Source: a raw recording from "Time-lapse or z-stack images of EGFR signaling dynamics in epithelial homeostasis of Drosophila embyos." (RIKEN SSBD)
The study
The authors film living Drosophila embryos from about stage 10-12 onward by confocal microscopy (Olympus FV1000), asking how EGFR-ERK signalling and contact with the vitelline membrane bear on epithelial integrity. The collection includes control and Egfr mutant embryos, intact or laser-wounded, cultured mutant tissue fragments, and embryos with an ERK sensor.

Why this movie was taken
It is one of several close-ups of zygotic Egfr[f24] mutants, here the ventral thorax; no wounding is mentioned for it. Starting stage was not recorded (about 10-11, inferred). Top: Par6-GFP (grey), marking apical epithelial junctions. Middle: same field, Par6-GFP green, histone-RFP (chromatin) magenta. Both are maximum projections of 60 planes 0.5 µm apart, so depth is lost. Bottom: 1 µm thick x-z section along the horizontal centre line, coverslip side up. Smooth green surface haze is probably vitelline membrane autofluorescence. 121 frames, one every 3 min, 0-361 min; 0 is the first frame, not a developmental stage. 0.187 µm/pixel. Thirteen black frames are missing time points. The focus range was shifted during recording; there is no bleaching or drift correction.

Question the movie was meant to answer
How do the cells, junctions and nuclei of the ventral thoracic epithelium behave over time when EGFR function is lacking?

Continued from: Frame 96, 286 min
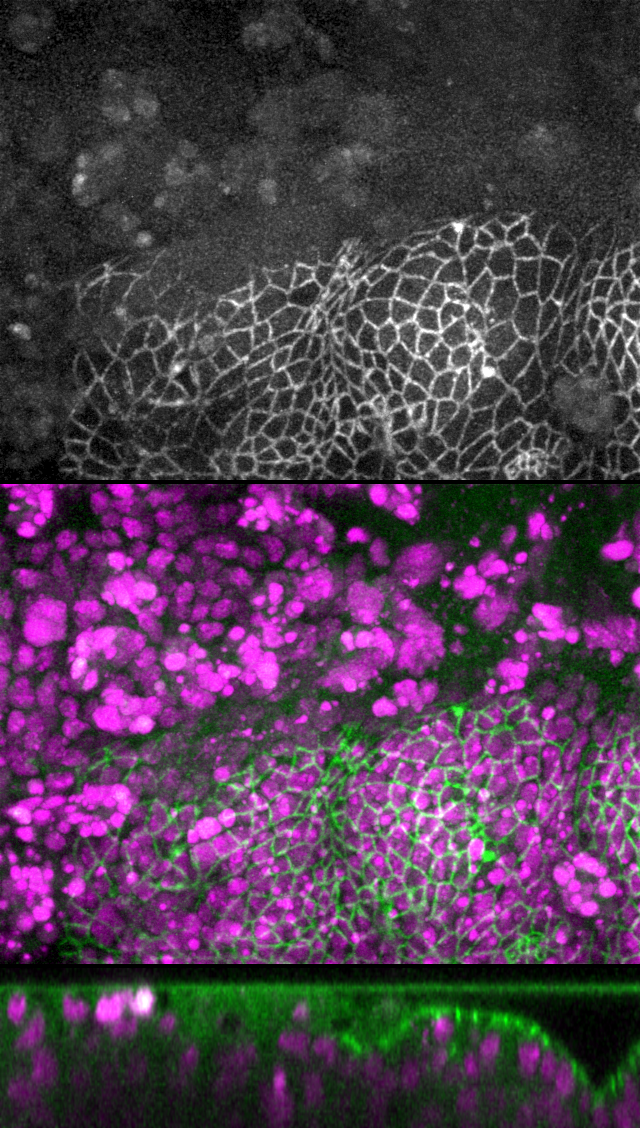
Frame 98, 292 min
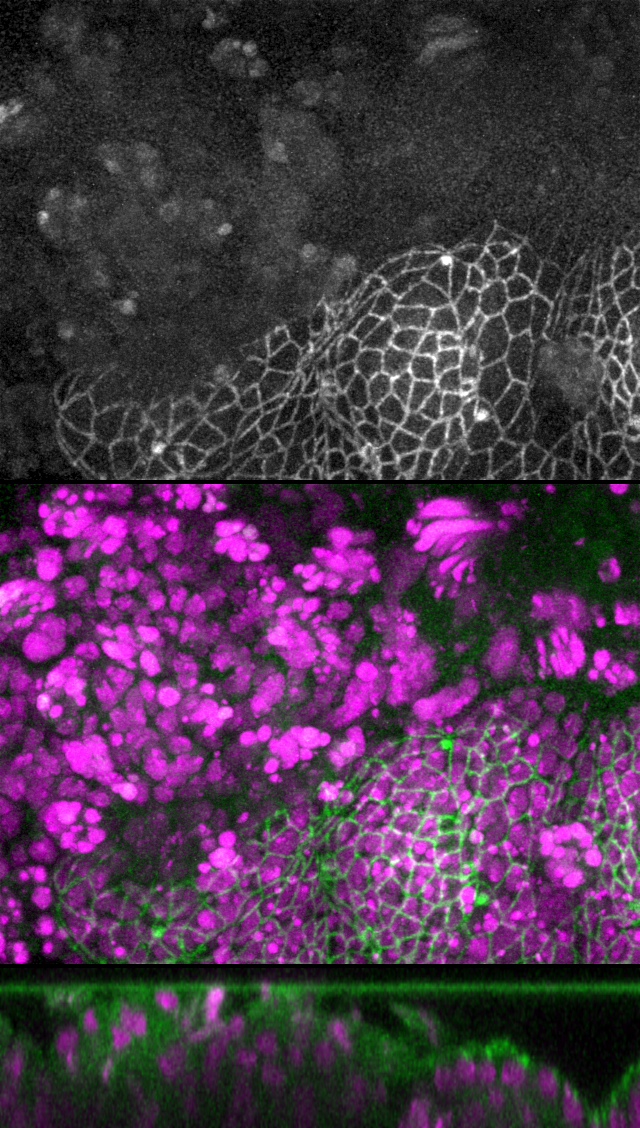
The surviving ectoderm is pulled further ventrally, and now unevenly. Recognisable Par6-bright junctions move about 13-15 µm on the anterior bulge but only 6-9 µm on the posterior one, so the seam tilts and the shared border becomes a slope. Rigid rotation alone would not explain this; local recoil or contraction probably contributes. The remaining mesh stays closed, showing that cell-cell contacts tolerate the strain.

Dorsal to the border, tissue with many nuclei but no Par6 mesh now lies close under the vitelline membrane in section, higher than the junction-lined posterior dome. Depth therefore cannot explain its missing junctions. It is probably internal tissue exposed by a breach, which strengthens the free-edge reading and weakens the unfolding I favoured at 286 min, although the anterior border's outlines fade as if it also curls under.

Some histone-rich bodies beyond the border appear as parallel bands while the sheet stays sharp, suggesting loose bodies moving during the z-stack.

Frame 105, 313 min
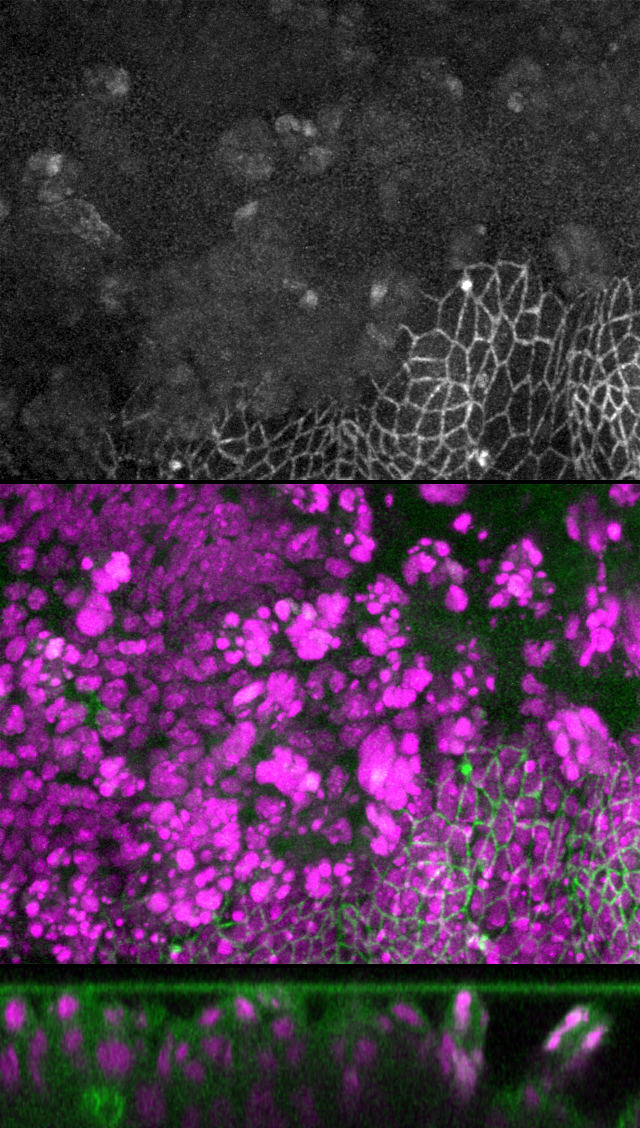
The ectodermal opening keeps widening, exposing more internal tissue. The posterior bulge moves roughly 8 µm further ventrally by 301 min, then returns about half that distance by 313 min, so the margin is swaying as well as retracting. Its remaining junctions form a closed mesh, with several apices stretched, while the anterior bulge is reduced to a strip of small apices at the edge of view. No edges meet.

In the exposed area, a slender Par6 mesh comes into view anteriorly from about 298 min, and in section it is a ring about 8 µm wide, roughly 20 µm below the vitelline membrane, by 313 min. This is an internal epithelial tube with a polarised lumen, possibly the salivary gland, given the earlier placodes, although trachea or foregut cannot be excluded. Around it, nuclei are packed without an overlying mesh, and by 310 min finer, aligned nuclei appear further dorsally, perhaps mesoderm or neural tissue. This strengthens the breach reading. Histone-rich clusters in the space beneath the vitelline membrane remain consistent with corpse-laden macrophages.

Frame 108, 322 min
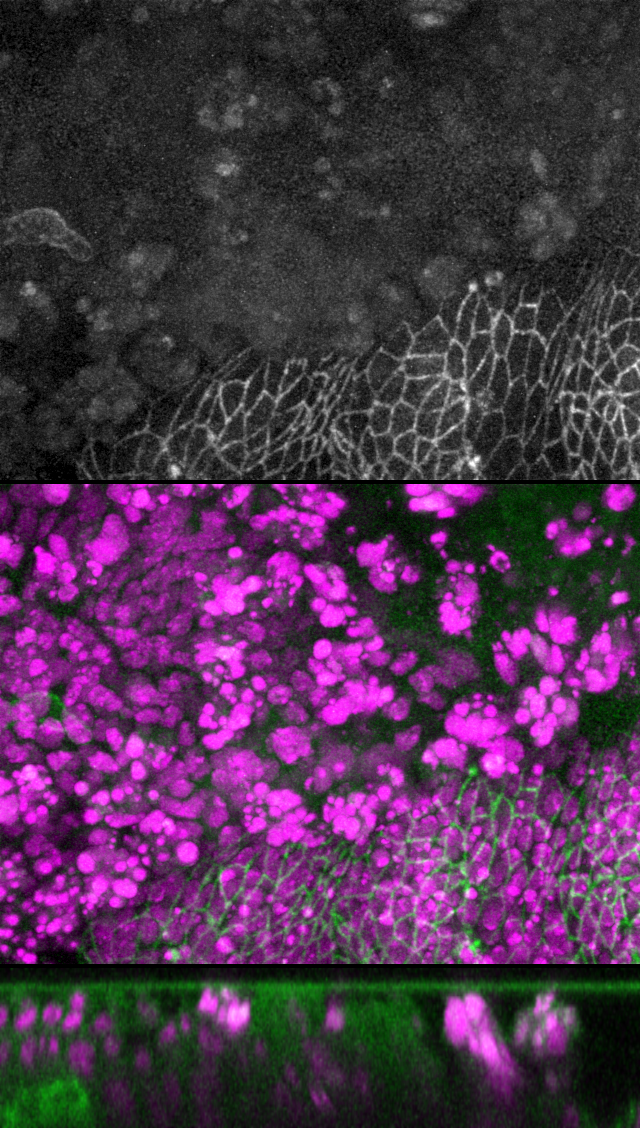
The border of the anterior ectoderm unrolls, bringing hidden cells back into view. The mesh edge reaches roughly 4-7 µm further dorsally by 319-322 min, yet recognisable junctions behind it stay within about 1.5 µm, and a Par6-bright spot on the posterior bulge moves only 1-2 µm. The sheet as a whole is therefore nearly still, and the edge gains ground because cells that lay folded, tilted or covered now face outward. The thin anterior strip becomes a broad, closed mesh of larger, often elongated apices over regular nuclei, so its shrinkage at 313 min was not mainly cell loss. The opening remains, as no opposite edge appears.

Internally, the probable salivary gland tube shifts roughly 6 µm anteriorly and its Par6 outline sharpens. Its section changes from an open ring to a more solid patch, probably because the plane now grazes its wall.

Histone-rich clusters rearrange within each 3-min step, independently of the nearly stationary posterior sheet, and several now sit along its margin. Rounded groups of unequal balls directly beneath the vitelline membrane best fit macrophages packed with corpses, although passive drift may also move them.

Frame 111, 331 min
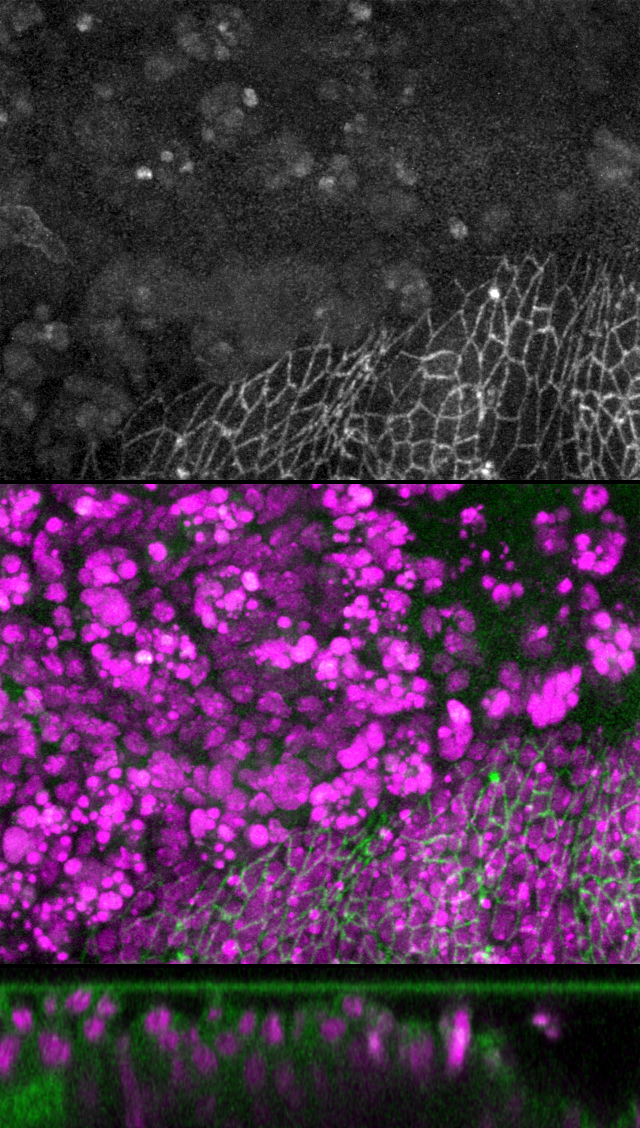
The ectoderm and the exposed interior now move in opposite directions, so they are not being carried together as one rigid body. Par6-bright spots on the posterior bulge shift about 3 µm posteriorly, mostly by 328 min, and the anterior sheet follows with its mesh closed. Meanwhile, the probable salivary gland tube slides roughly 4 µm anteriorly and dims, leaving only its tip in view. Loss of attachment at the border probably lets the layers slip past each other. Cells at the seam and along the posterior bulge's margin stay narrow and stretched, but the margin gains only a few micrometres dorsally and no opposite edge appears, so the breach persists.

Histone-rich clusters regroup at every step, far faster than the sheet moves. Many carry faint Par6 signal with bright specks, perhaps remnants of ectodermal cells engulfed by macrophages, although corpse autofluorescence could contribute. In section, two large clusters have left the plane, uncovering rounded nuclei close beneath the vitelline membrane with no junction layer above them, further support for exposed internal tissue.

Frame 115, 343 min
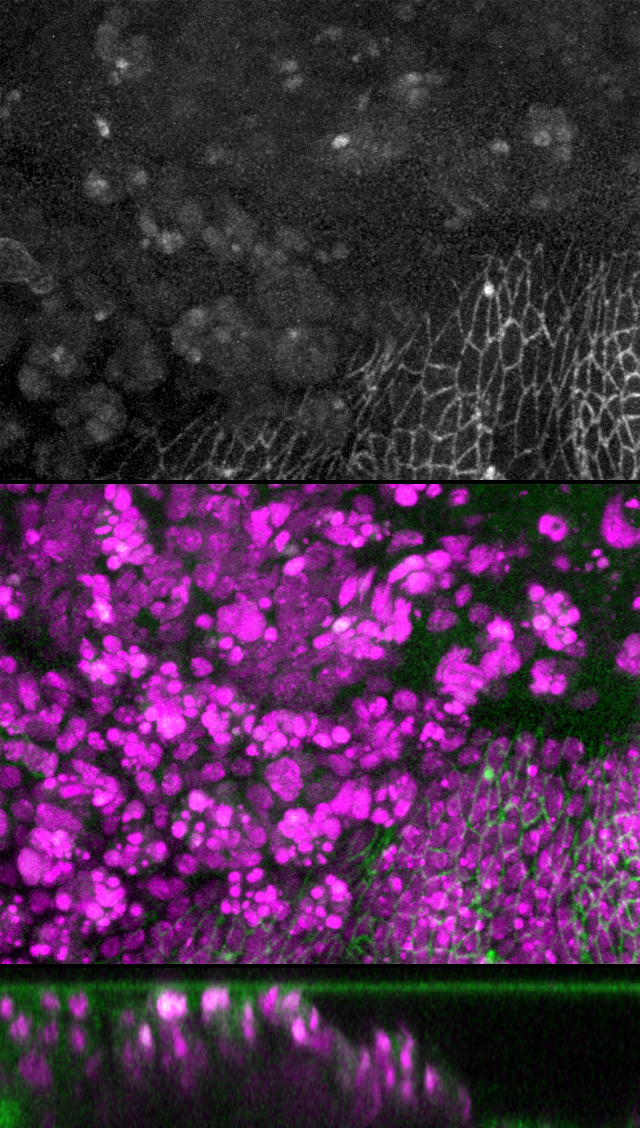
The anterior ectoderm is drawn ventrally again, while the posterior bulge stays almost anchored. Mainly from 337 min, the anterior margin retreats roughly 8-10 µm, with cells behind it moving about 7 µm, leaving a strip of cells, yet a Par6-bright spot on the posterior bulge shifts only about 1-2 µm. Cells at the seam stretch into narrow shapes without a visible break, so junctions probably carry this uneven pull. The strip still has a mesh, so withdrawal or folding explains its shrinkage better than cell loss.

The probable salivary gland tube also moves about 5 µm ventrally, so the opposed sliding noted at 331 min was temporary. Twisting or contraction of the embryo could move both layers.

By 343 min, a mass of fine, crowded nuclei, perhaps mesoderm or neural tissue, is more exposed dorsal to the sheet. In section, tissue without a junction line forms a dome near the vitelline membrane, consistent with interior protruding through the breach. Histone-rich clusters keep regrouping around it and against the seam, probably as corpse-laden macrophages; streaked profiles probably reflect motion during the z-stack.

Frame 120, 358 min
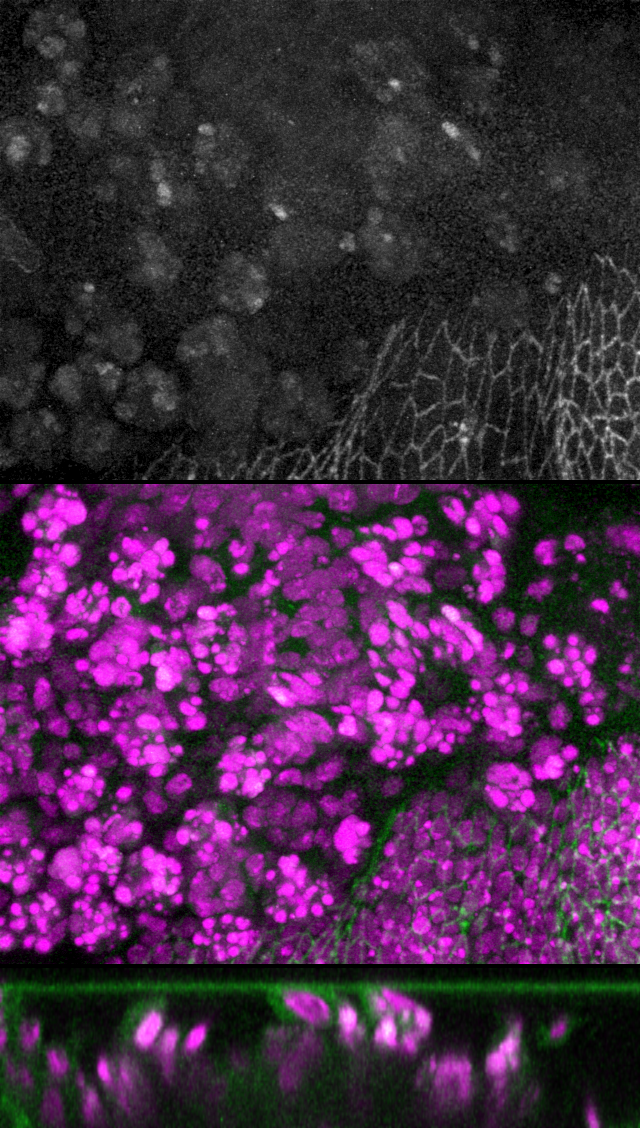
The posterior bulge, almost anchored until now, also yields, so the breach persists on both sides of the seam. Its margin next to the seam drops roughly 6-8 µm ventrally, mostly after 352 min, while junctions deeper in the sheet shift only about 3-4 µm. The margin probably folds under or its cells lose apical contacts. The Par6-bright spot there fades from 352 min and is gone by 358 min, perhaps shed, internalised or out of range. The remaining cells form a closed mesh, stretched toward the opening; the anterior sheet is only a thin strip.

The exposed interior loosens: gaps appear among its fine nuclei, and in section the compact dome becomes a sparser mass with clusters directly below the vitelline membrane. Movement into another level could contribute.

Histone-rich clusters keep changing neighbours, and several anterior ones now separate into rounded, faintly Par6-positive bodies about 10 µm across, each packed with unequal chromatin balls. That cell-like size strengthens the corpse-laden macrophage reading, without proving engulfment. No opposite edge appears: surviving junctions hold the sheet together but do not reseal it.

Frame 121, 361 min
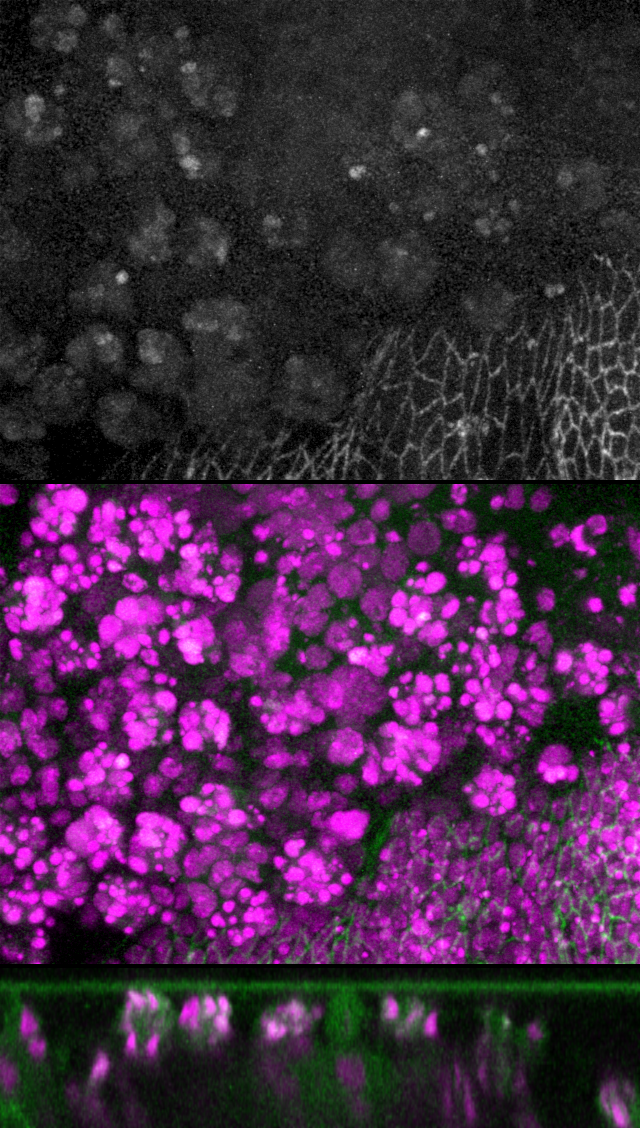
The epithelium ends the movie open: the surviving posterior ectoderm barely moves in this last step, and its stretched but closed mesh still stops at the dorsal margin, with no opposite edge in view. Within surviving patches, cell-cell junctions persist without zygotic EGFR beside the lost tissue, but they do not restore a continuous surface.

The exposed interior keeps rearranging. Beyond the margin, nuclei that looked elongated and crowded now appear as rounder, paler, more separate bodies about 5 µm wide. Their diffuse chromatin suggests that some internal cells are still intact, although motion at 358 min may have exaggerated the change. The faint outline of the probable salivary gland leaves view.

Several histone-rich clusters resolve into rounded bodies, and in section a row of them lies just beneath the vitelline membrane, with chromatin balls set within faint Par6 signal. This again fits corpse-laden macrophages outside the breached sheet, though without a macrophage marker aggregates of dying cells remain possible.

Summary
The ventral ectoderm is a single-layered sheet held together by apical junctions, which Par6 outlines. EGFR signalling is known from other work to support ventral cell fate and survival. At 0 min the mutant sheet is largely continuous and contains dividing cells. Paired, probable salivary placodes constrict from about 15 min and tighten until they drift out of view anteriorly at about 84 min. Compact chromatin bodies accumulate from about 24 min, and from 66 to 135 min their fragmentation suggests apoptosis spreading from the anterior and midline, mostly beneath a Par6 mesh that still joins both flanks.

The flank ectoderm is then drawn ventrally, faster than the midline moves, so the sheet between them narrows by nearly half from 135 to 180 min, while a probable tracheal pit deepens until about 202 min. A border on the dorsal side of this flank appears by 177 min. After a partial return, the sheet moves ventrally again from about 259 min, with later swings, and by 292-313 min nuclei without an overlying mesh and an internal tube, possibly salivary, indicate a breach dorsal to the border. Histone-rich clusters, probably corpse-laden macrophages, gather beneath the vitelline membrane. At 361 min the surface is still open.

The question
Partly. Without zygotic EGFR, many ventral nuclei become compact and fragmented, most clearly by 135-180 min. This fits other work, in which Egfr-null embryos show widespread epidermal apoptosis from stage 11 that almost disappears when the death gene *hid* is also removed [PMC6231689]. Junctions outlast this: ventral outlines become thin and dim but mostly closed while in view, and flank cells keep closed polygons (180, 271 and 322 min) and stretch near the margin without visibly separating (322 and 361 min). The main exception is the anterior bulge's dorsal rim, where outlines vanish or fold under at 280-286 min. The failure therefore looks like regional loss and failed resealing rather than general junction collapse. Sections at 292-361 min, with nuclei near the vitelline membrane but no junction line above them, support a breach. The moment of rupture is not seen, because the lost tissue lay outside the view and depth dims Par6. Without a control or death marker here, EGFR dependence and apoptosis remain inferred.

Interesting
1. The dorsal margin's Par6-rich band looks taut at 271 min but is gone by 280 min, and no closure follows. A contractile cable may form without lasting, as the dorsal epidermal edge normally builds an actomyosin cable [PMC5851697], though a fold could look similar (low to moderate confidence). Imaging myosin II with an amnioserosa marker, and cutting the band with a laser in mutants and controls, would test this.

2. Histone-rich clusters regroup within minutes, independently of the sheet, and by 358-361 min form rounded bodies about 10 µm wide with faint Par6 signal. Macrophages may escape through the breach and engulf ectodermal corpses (moderate confidence). A macrophage marker with a caspase reporter, and mutants lacking macrophages, would show whether they clear debris or affect the opening.

3. Probable salivary placodes constrict and a tracheal pit invaginates while neighbouring tissue dies, suggesting that apical constriction tolerates loss of zygotic EGFR (moderate confidence; identities rest on position and shape). In other work mitosis can drive tracheal invagination alone or together with EGFR signalling [PMC6707767]. Salivary and tracheal markers, with an ERK sensor and controls, would confirm identity and test timing and any residual signalling.

